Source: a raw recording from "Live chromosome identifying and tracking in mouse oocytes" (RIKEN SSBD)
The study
The authors film single live mouse oocytes in 3D through meiosis I and follow individual chromosomes, to ask how their size and position on the spindle relate to segregation errors.

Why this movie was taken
It is one of nine control recordings in this set, B6D2F1/J oocytes given control IgG for comparison with Trim-Away (antibody-directed degradation) of the cohesin subunit Rec8. Rec8-depleted oocytes are not included. Mouse age, IgG dose and treatment time are unknown. Left: maximum projection of 17 confocal planes 1.5 µm apart; magenta is H2B-SNAP (chromosomes), green is tdTomato-CENP-C (kinetochores), overlap whitish; channel identities are inferred from appearance. Right: transmitted light, middle plane, same field. Each panel is 30.4 µm wide, only part of the oocyte. 200 frames, 3 min apart according to the archive, 0 to 597 min from the start of recording; no printed clock. The file name indicates top-hat filtering and registration; black edges come from registration. The field appears to follow the chromosomes, so their travel through the cell is not shown directly. The spindle is unlabelled and may lie at any angle; depth is lost in the projection. Contrast is fixed per channel, without added bleach correction.

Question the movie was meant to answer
How do the chromosomes and their kinetochores change in arrangement and position over the recording in a control oocyte?

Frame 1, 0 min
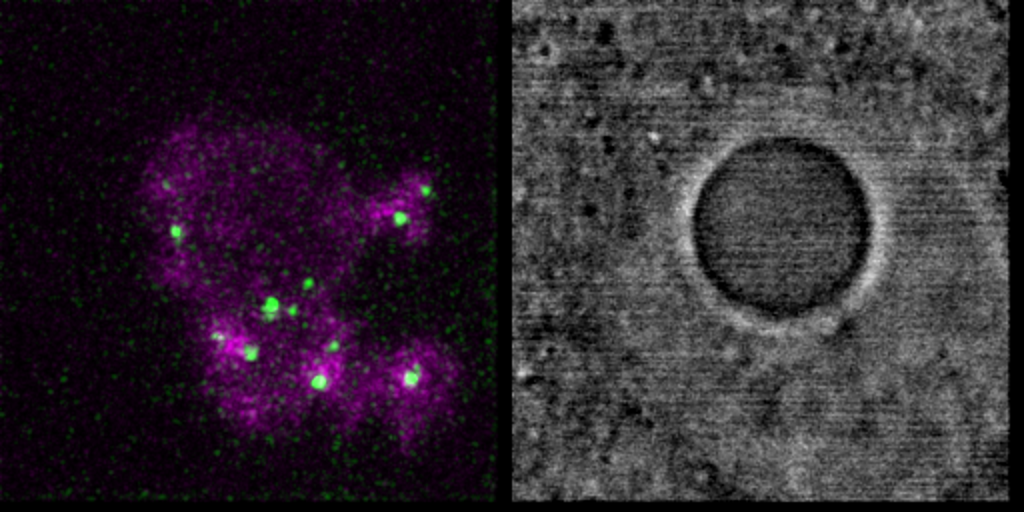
This is a fully grown mouse oocyte still held in prophase I, with its nucleus, the germinal vesicle, apparently intact. Its genome is 20 bivalents, each a pair of homologous chromosomes linked by crossovers and by Rec8 cohesin along the sister arms. In normal meiosis I, the nuclear envelope breaks down, the chromosomes condense, and a spindle without centrosomes assembles around them. Each homologue's paired sister kinetochores act as one unit, so the bivalent is pulled toward both poles until separase cuts arm cohesin and the homologues part. Pericentromeric Rec8 is protected, keeping sisters together for meiosis II. This control, given IgG that should leave Rec8 intact, shows how chromosomes and kinetochores behave with cohesion in place.

The large smooth sphere in transmitted light, about 11 µm across, is the nucleolus, surrounded by fairly even nucleoplasm, with granular cytoplasm probably beyond. H2B-SNAP is diffuse over and around the nucleolus and denser in several patches beside it, with no separate bivalents, so chromatin is still largely decondensed. CENP-C marks only about a dozen foci of unequal brightness, far fewer than the 40 expected sister-kinetochore pairs. Centromeres are therefore probably clustered in heterochromatic chromocentres, although projection overlap and faint foci also lower the count.

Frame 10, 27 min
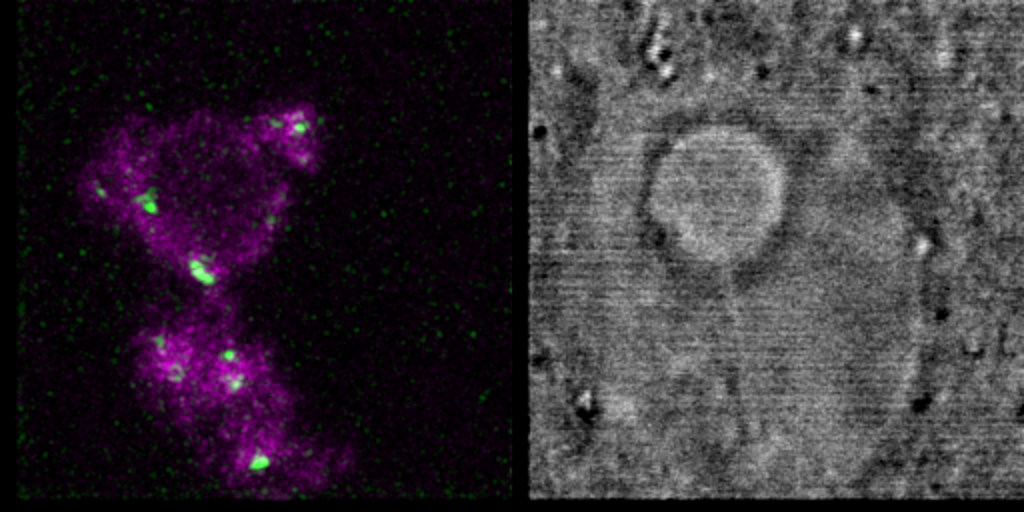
The oocyte is still at the germinal vesicle stage but seems to be nearing its exit from prophase arrest. Its arrangement barely changes from 6 to 18 min, then shifts quickly. By 27 min the nucleolus spans about 8 µm, against roughly 10-11 µm earlier. A focus shift, suggested by its reversed contrast, could contribute, but the H2B-SNAP shell around it in the projection has narrowed too, so it is probably starting to disassemble, as expected when Cdk1 activity rises.

The chromatin away from the nucleolus has stretched into a chain joined to it by a narrow neck. Nuclear rotation or chromatin movement could explain this, since no spindle is expected inside an intact nucleus. H2B-SNAP remains diffuse, without distinct bivalents, and CENP-C foci remain clustered, several at the nucleolar surface.

A smooth boundary still separates nucleoplasm from granular cytoplasm, so breakdown is not evident; a fine line running from the nucleolus may be an envelope fold.

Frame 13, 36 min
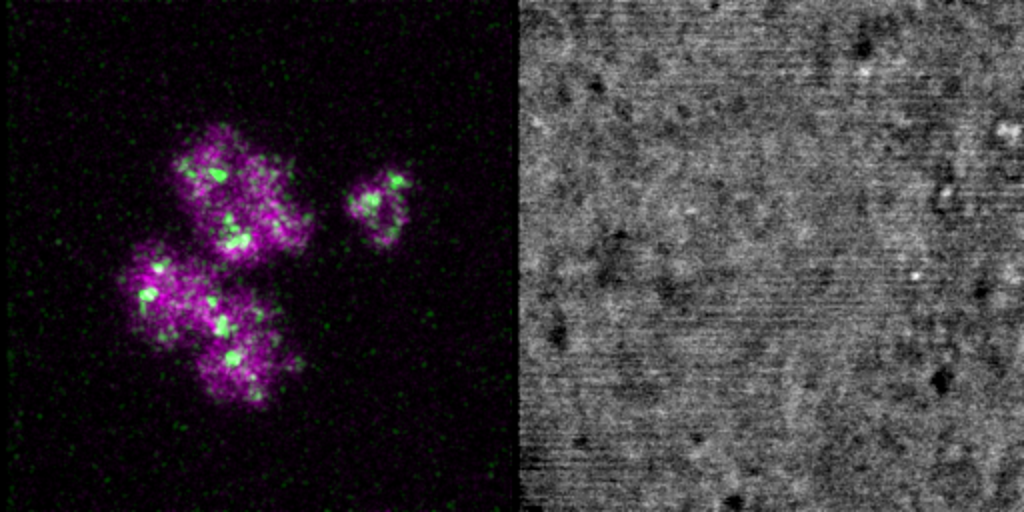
The oocyte is now leaving prophase arrest: the nucleolus dissolves and the germinal vesicle probably breaks down. The nucleolus shrinks from about 8 µm to a roughly 2 µm remnant by 30 min, leaves only a faint trace at 33 min and cannot be traced in the imaged plane at 36 min. Its H2B-SNAP shell collapses inward over the same frames, so this is not just a focus shift, and the earlier reading of disassembly holds. The boundary between smooth nucleoplasm and granular cytoplasm is faint at 30 min and untraceable by 36 min, as expected if Cdk1 has disassembled the lamina and envelope, though focus may contribute.

Without its nucleolar scaffold, the chromatin draws together, from at least 23 to about 17 µm long, probably through condensation. One clump that flanked the nucleolus separates by 30 min and stays apart. Individual bivalents are still unresolved.

CENP-C clusters begin to split into smaller foci, and fine CENP-C speckle increases over the chromatin, possibly non-centromeric binding. No spindle-like order is evident.

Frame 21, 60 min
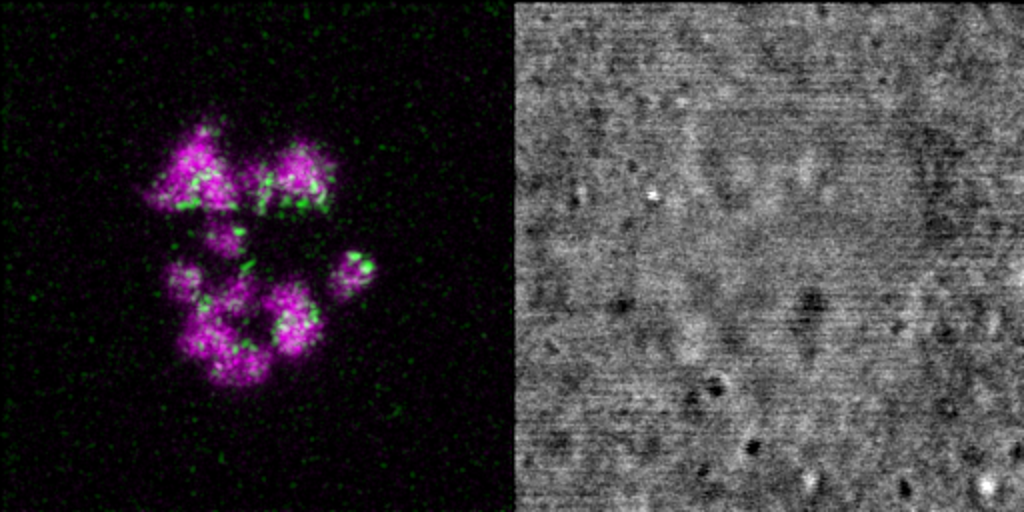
The oocyte's chromosomes are condensing and beginning to individualise, as expected in early prometaphase. H2B-SNAP becomes denser and sharper-edged, and by 57-60 min the chromatin has resolved into several compact masses, although most probably still contain more than one bivalent. The clump I described as staying apart does not: it meets the upper group by 45 min, at least in projection. A different small mass, about 3 µm long, buds from the lower group at 48-51 min and is separate by 57 min, with CENP-C foci concentrated at one end; it may be a single bivalent.

The largest CENP-C clusters persist until about 45-51 min, then break into smaller, dimmer foci by 54-57 min, probably as chromocentres come apart and centromeres separate. A ring-shaped body 2-3 µm across, seen only at 39-42 min near the former nucleolus, may be its last remnant or a vesicle. By 60 min many foci line the edges of chromatin facing the cleared centre. That inward bias suggests kinetochores are engaging a central microtubule mass, known in mouse oocytes at this stage, but microtubules are unlabelled and nothing bipolar is evident.

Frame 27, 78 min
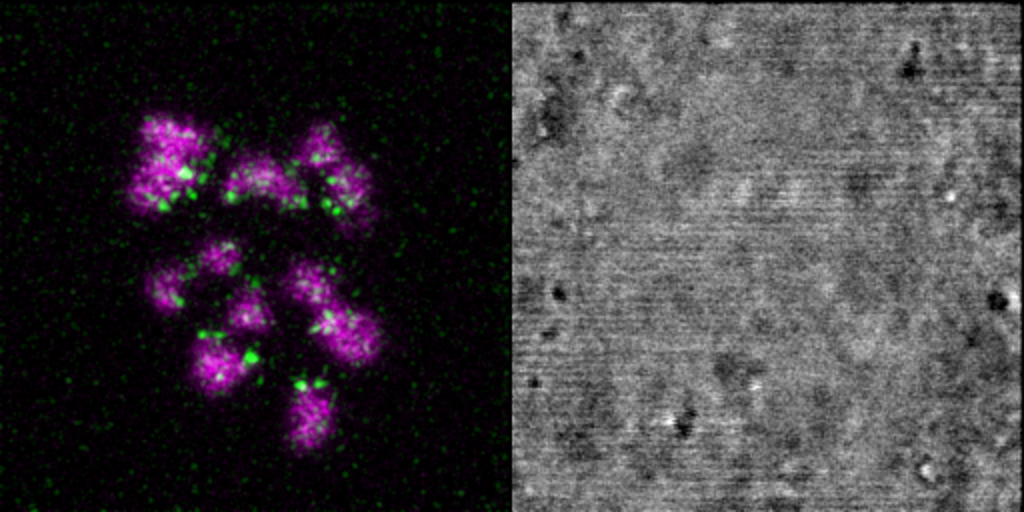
The oocyte's chromosomes are spreading apart and individualising further, as expected in early prometaphase, about 40 min after probable envelope breakdown. Chromatin extends from about 16 to 20 µm along its long axis. From 63 to 72 min the lower group opens gradually from a near-continuous ring into about seven masses, while one upper clump splits more slowly and the other stays compact. Some masses, 3-4 µm across, may be single bivalents, but too few are resolved to account for all 20.

CENP-C foci now protrude at chromatin edges, mostly facing inward. The lowest mass carries two at its inner end: if it is one bivalent, both homologues' kinetochores point the same way, so it is not yet bioriented. Kinetochores inside, arms outside, fits chromosomes on a growing microtubule ball, as known in mouse oocytes, though the spindle is unseen.

The small isolated mass fades from 66 min and is gone by 72 min, probably having left the imaged depth.

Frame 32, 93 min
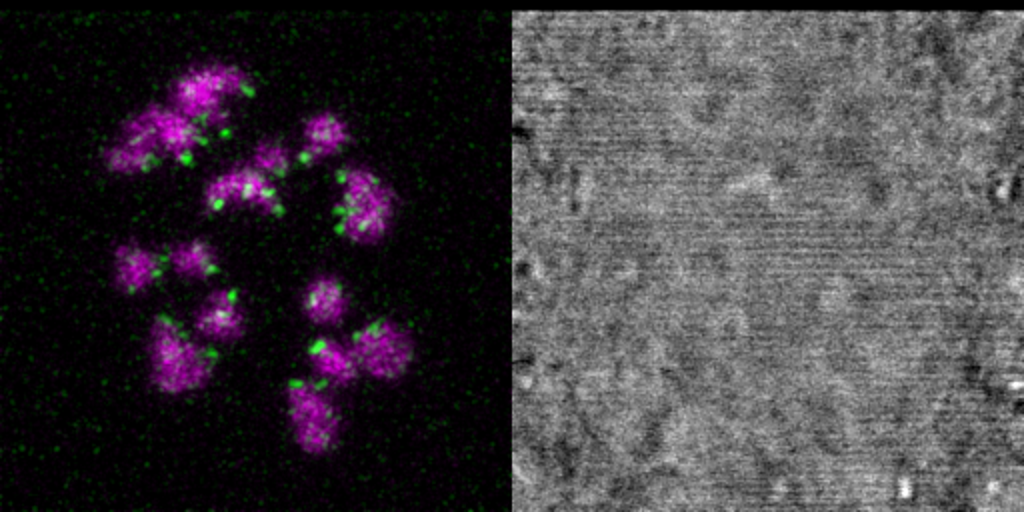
The oocyte's bivalents are still spreading apart in early prometaphase, and most kinetochores continue to face the interior. The chromosome array grows gradually in both projected dimensions, from about 20 × 15 to 23 × 18 µm, so a simple tilt in one direction is unlikely to explain it. An expanding central microtubule mass probably carries or pushes the chromosomes outward, with chromokinesins acting on the arms, but the spindle is unseen.

Individualisation also continues, from roughly ten to thirteen resolvable masses. The compact upper clump becomes two-lobed by 84 min, then elongates, while the large lower mass broadens before resolving into two at 93 min. These steps probably reflect neighbouring bivalents parting; intact bivalents are expected here, and nothing suggests homologue separation.

CENP-C foci stand out more clearly at inner edges, including repeatedly at the inner end of the lowest mass, which supports a persistent inward bias. No plate or consistent opposite-facing kinetochore pairs have formed, so biorientation is not evident. The projection cannot show whether the chromosomes form a shell or a belt.

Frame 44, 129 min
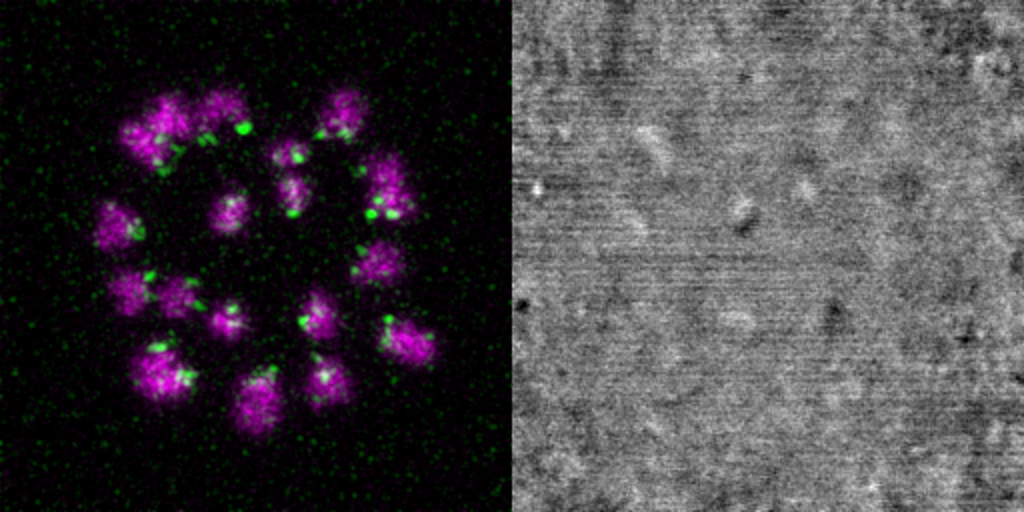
The oocyte's bivalents are now arranged around a central space, and many kinetochores still face inward, as in early prometaphase. The array is no longer growing overall: it shortens from about 23 to 21 µm while widening from 18 to 20 µm, becoming a rounded ring with several chromosomes inside it. Redistribution over a microtubule mass could do this, as could a change in its tilt. A belt around the forming spindle, known from other mouse oocytes, seen obliquely would fit, but so would a shell, with inner chromosomes lying above or below the centre.

Individualisation continues, to about sixteen or seventeen masses. The inner upper mass parts into two rods by 111-117 min; one then resolves into two small masses by 129 min, while the right-hand mass divides between 123 and 129 min. Overlapping bivalents probably came apart, although stretching cannot be excluded. The other rod briefly carries CENP-C at both ends, then rounds up, so stable biorientation is not shown.

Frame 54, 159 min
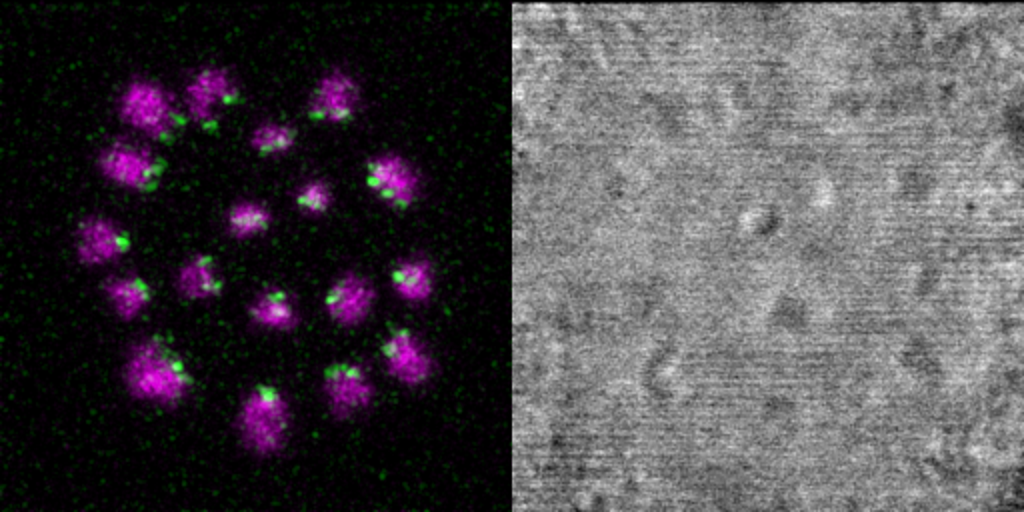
The oocyte's bivalents are now almost fully individualised and evenly spaced, still with their kinetochores turned inward. This is prometaphase about two hours after probable envelope breakdown, without a visible plate. About eighteen masses are resolved, close to the 20 bivalents expected; projection overlap or loss from the imaged depth could hide the rest. A touching pair in the upper left group parts by 144-150 min. A mass at the right edge is two-lobed at 135-138 min but single and compact by 144 min, so it may be one bivalent transiently stretched, or two overlapping.

The array grows modestly, from about 21 × 20 to 23 × 21 µm. CENP-C foci lie on the inward edges of the outer bivalents, often two side by side, but overlap the chromatin of the smaller inner ones. Inner bivalents lying above or below a microtubule ball would look like this. So would a belt seen along the spindle axis with some bivalents already inside it: in other mouse oocytes a belt is present about 30-120 min after envelope breakdown, before chromosomes invade the central space (PMC6680117). The projection cannot separate the two. Stable biorientation is still not evident.

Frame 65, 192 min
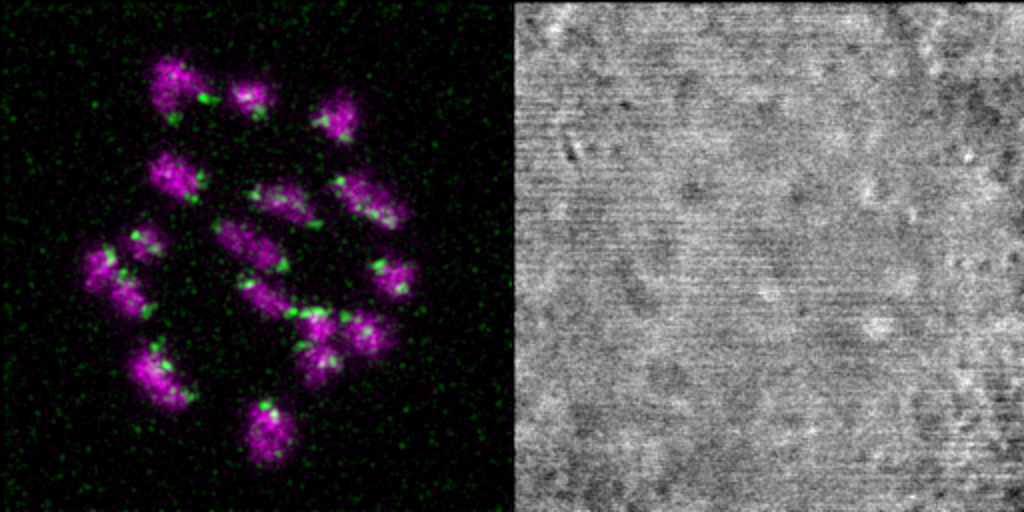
The oocyte's bivalents are starting to be pulled in two directions, the first convincing sign of biorientation here, roughly two and a half hours after probable envelope breakdown. From 171 to 186 min the central bivalent lengthens from about 3 to 5 µm, with CENP-C foci moving to opposite ends. A neighbour below it elongates to about 4 µm in the same way, nearly parallel. A shared axis suggests the microtubule mass is becoming bipolar, with opposing kinetochore forces stretching bivalents while crossovers and arm cohesin hold the homologues together. Some lengthening could be rotation from an end-on view.

Two small inner masses draw together by 180 min and overlap, so their combined rod-like shape need not be one stretched bivalent. The two-lobed mass at upper right is equally ambiguous.

Reorientation is uneven: the lowest and several upper bivalents keep CENP-C on their inner side. Three masses gather at lower right, but no plate has formed.

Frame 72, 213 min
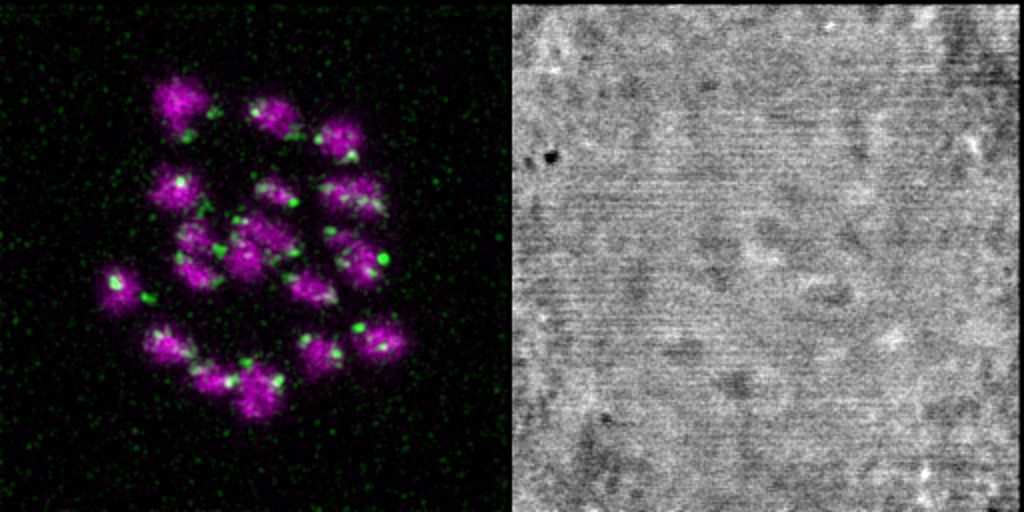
The oocyte's bivalents are still reorienting in prometaphase, and they are drawing inward rather than settling onto a plate. The array shrinks from about 25 × 20 to 21 × 18 µm, and its lower centre becomes more crowded as masses on the left move inward. Congression could explain this, but so could a tilt of the whole array.

Two elongated masses, at upper right and lower left, each part into two by 195-198 min. The upper right pair closes up again by 210 min, so this is better explained by neighbouring bivalents than by homologues separating. About 19-20 masses are now countable, matching the expected 20 bivalents.

From 198 to 207 min several rods lie nearly parallel, with CENP-C at their ends, supporting a shared spindle axis. This alignment then loosens. One rod below centre keeps end foci, but crowding makes identities uncertain, and many outer kinetochores still face inward. Biorientation is therefore probably partial and still being corrected.

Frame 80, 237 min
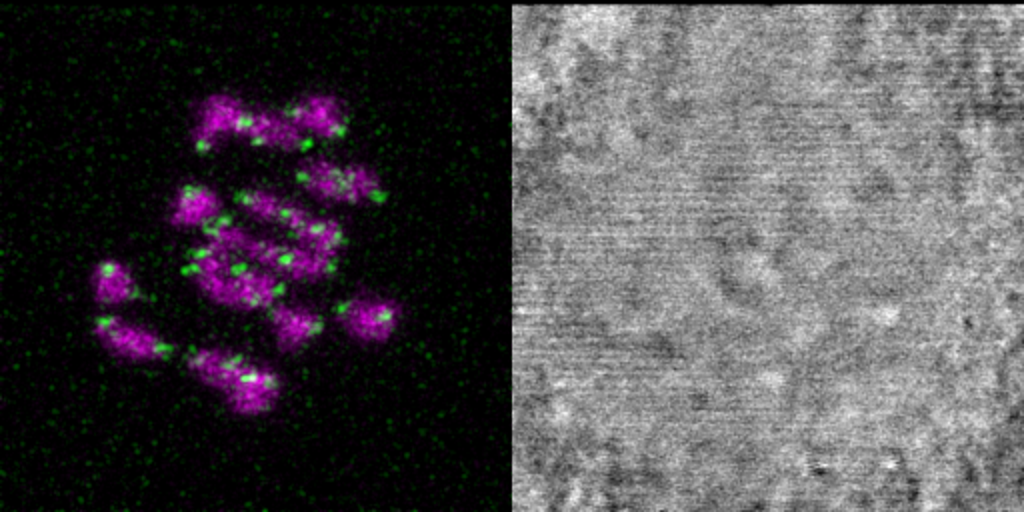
The oocyte's bivalents are biorienting more widely, and a shared spindle axis is now clearer, about three and a half hours after probable envelope breakdown. The alignment I described as loosening returns: from 222-228 min more bivalents lie as nearly parallel rods, many with CENP-C at opposite ends. The clearest, at lower left, stretches from about 3 to nearly 5 µm and remains continuous, as expected when opposing kinetochore pulls are resisted by crossovers and arm cohesin.

Inner bivalents, joined by neighbours from the right, draw together by 234-237 min into a crowded group about 9 × 7 µm, probably through congression, although projection overlap contributes. The whole array, about 18 × 19 µm, barely contracts and still has outliers on both sides, so no compact plate has formed. Some outer bivalents still lack clear opposite-end foci, suggesting incomplete biorientation.

The lowest two masses part by 222 min and touch again by 237 min, as neighbouring bivalents would; nothing indicates homologue separation.

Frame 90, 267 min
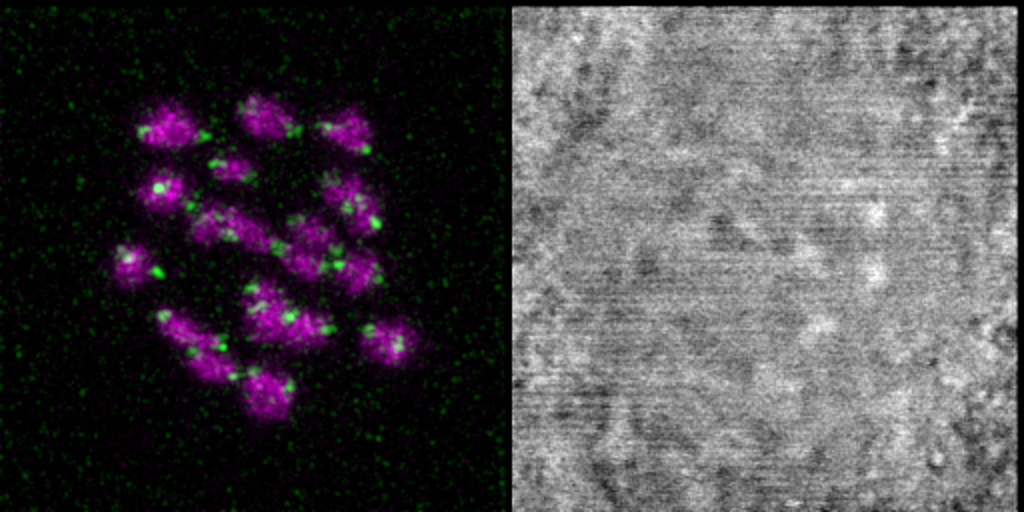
The oocyte's bivalents remain in prometaphase nearly four hours after probable envelope breakdown. They spread more evenly, while the shared spindle axis persists. The crowded inner group opens from 243 to 252 min into roughly parallel rods with gaps between them. Because the array stays about 18 × 19 µm, my congression reading of that crowding now looks weak; projection overlap or temporary gathering fits better. Bivalents still lie far apart along the apparent spindle axis as well as across it, so no plate has formed.

Biorientation probably widens: many rods, and some outer bivalents, carry CENP-C at both ends along similar oblique lines. The lower central rod reaches about 5 µm by 258 min, but it also carries bright foci partway along and broadens at 264-267 min, so it may be two overlapping bivalents rather than one held under tension. A few rounder bivalents remain ambiguous.

The upper band resolves into three masses by 261 min, and one lower mass leaves the lowest one to lie against the lower-left rod. Such changes of neighbour indicate separate bivalents shifting, not homologues separating.

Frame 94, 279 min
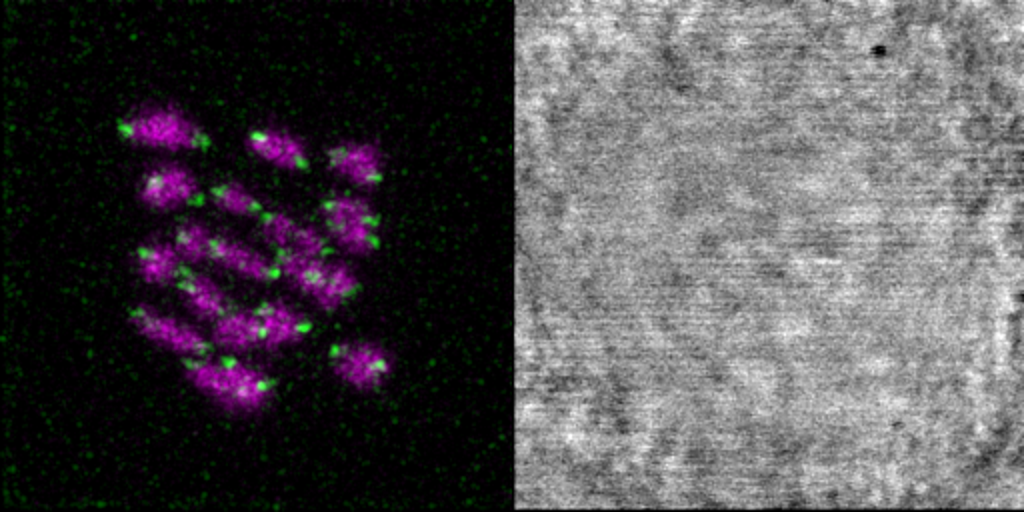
The oocyte's bivalents are biorienting further in prometaphase and drawing in slightly along the spindle axis. Nearly all the rods now lie parallel, with CENP-C at opposite ends, as expected when kinetochores are pulled toward both poles. The uppermost left bivalent stretches from about 4 to 4.5 µm between its end foci, and the lower-right one, previously ambiguous, shows foci on opposite sides by 279 min.

The left and lower-right outliers both move inward, so the array narrows from about 18 to 16 µm roughly along this axis while its other dimension changes little. This may be early congression, though tilt could contribute, and bivalents still span too much of the axis to form a plate.

One bivalent leaves the lower central group by 270 min and slides toward the left-hand rods, intact with foci at both ends. A lower-left rod merges in projection with the lowest mass, and the right-hand pair separates, then overlaps again. These are neighbours shifting; no homologues visibly part.

